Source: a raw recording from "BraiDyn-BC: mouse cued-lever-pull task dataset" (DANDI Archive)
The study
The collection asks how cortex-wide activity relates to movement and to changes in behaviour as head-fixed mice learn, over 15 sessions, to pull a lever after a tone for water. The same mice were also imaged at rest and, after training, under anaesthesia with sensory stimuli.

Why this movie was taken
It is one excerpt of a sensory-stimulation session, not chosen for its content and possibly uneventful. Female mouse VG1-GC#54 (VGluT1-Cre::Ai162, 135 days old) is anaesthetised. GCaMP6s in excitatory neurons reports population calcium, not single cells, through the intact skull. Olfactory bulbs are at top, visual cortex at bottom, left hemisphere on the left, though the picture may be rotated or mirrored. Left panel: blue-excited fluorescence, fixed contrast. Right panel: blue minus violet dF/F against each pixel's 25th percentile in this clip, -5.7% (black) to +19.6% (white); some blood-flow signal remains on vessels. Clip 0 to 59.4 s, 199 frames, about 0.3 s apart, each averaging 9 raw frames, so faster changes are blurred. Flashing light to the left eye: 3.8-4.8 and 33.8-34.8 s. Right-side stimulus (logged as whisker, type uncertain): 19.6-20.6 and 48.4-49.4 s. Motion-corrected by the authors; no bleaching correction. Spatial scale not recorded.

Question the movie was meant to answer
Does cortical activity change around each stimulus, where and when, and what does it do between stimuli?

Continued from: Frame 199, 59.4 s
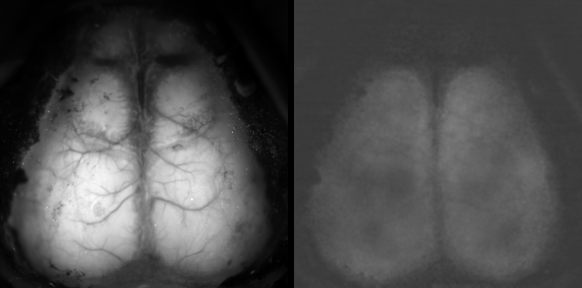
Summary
The excitatory neurons of this anaesthetised cortex alternate between shared activity and shared silence, with peaks about 2 to 6 s apart (median 2.4 s). In an Up state, recurrent excitation, corticocortical and callosal axons and thalamus probably keep many areas firing together. Fatigue and inhibition then probably end it, and GCaMP6s decay trails the silence. The hemispheres usually match, but the path varies. Activity ran front to back at 15.3-15.9, 18.0-20.1 and 26.4-27.3 s, retreated forward at 10.8-11.7 and 23.4-25.5 s, and started posteriorly at 34.2, 42.9 and 50.4 s. A left medial parietal/somatosensory focus preceded global Up states at 28.8 and 48.0 s, whereas both sides led at 56.1 s. The strongest phase, at 31.8 s, had no stimulus. Deep silences came at 14.7, 22.8, 26.4, 45.3 and 55.5 s. Medial somatosensory patches dominated some Up states (0.0, 31.8, 57.0 s) and lagged in others (18.9, 27.6, 53.7, 59.4 s). The olfactory bulbs followed a slower course of their own.

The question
The movie answers this partly. Three stimuli met Up states already under way (3.6, 19.2 and 48.3 s); the second flash met quieter cortex. A response to light is probable. About half a second after onset of each left-eye flash, right visual cortex stepped up more than left (4.2 and 34.2 s); no other pair of moments 30 s apart shows so large a combined right-sided step. The second step opened a posterior-led wave, as flash-evoked slow waves do in other anaesthetised mice (PMC9722264), and both were followed by a dip and posterior regrowth (5.4-6.6, 35.7-37.2 s). In two other mice of this collection, three of four left-eye flashes were likewise followed by a right-biased posterior rise within about 0.7 s. Yet a similar right-biased start came without light at 50.4 s. Both right-side stimuli were followed at about half a second by a left-sided step in lateral somatosensory cortex (20.1 and 48.9 s), but it was broad and rode on existing waves, so a touch response is only possible. Between stimuli, the bilateral Up-Down cycling is clear (14.7-15.9, 26.4-29.4, 53.1-59.4 s). Two trials each, with delays judged after the fact, cannot prove evoked activity.

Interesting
1. The medial somatosensory patches swap between leading and lagging, which could reflect local fatigue and recovery. The swapping is clear (53.7, 56.1, 59.4 s); the cause is a guess. Test whether earlier local activity predicts later recruitment across many cycles, then silence one patch optogenetically.

2. A paired posterolateral site stays dim at 18.9 and 59.4 s, yet peaks late at 32.1 s and outlasts its neighbours at 52.2 s. The rises after both flashes include it on the right, so it is probably in or beside visual cortex. It may have distinct thalamic or callosal coupling. I am fairly sure of the pairing, less of the area. Map visual areas in this mouse, then silence the callosum or visual thalamus.

3. The olfactory bulbs peak near 11, 21, 32, 41 and 51 s, sometimes as cortex quiets (50.1 s); the 21 s peak is small and the signal stays raised between 32 and 41 s. Spacing of roughly 9-11 s suggests slow bulbar activity or vasomotion. The mismatch with cortex is fairly certain, its neural origin uncertain. Analyse the violet channel alone, and record respiration and bulbar spikes with and without blocking the nostrils.

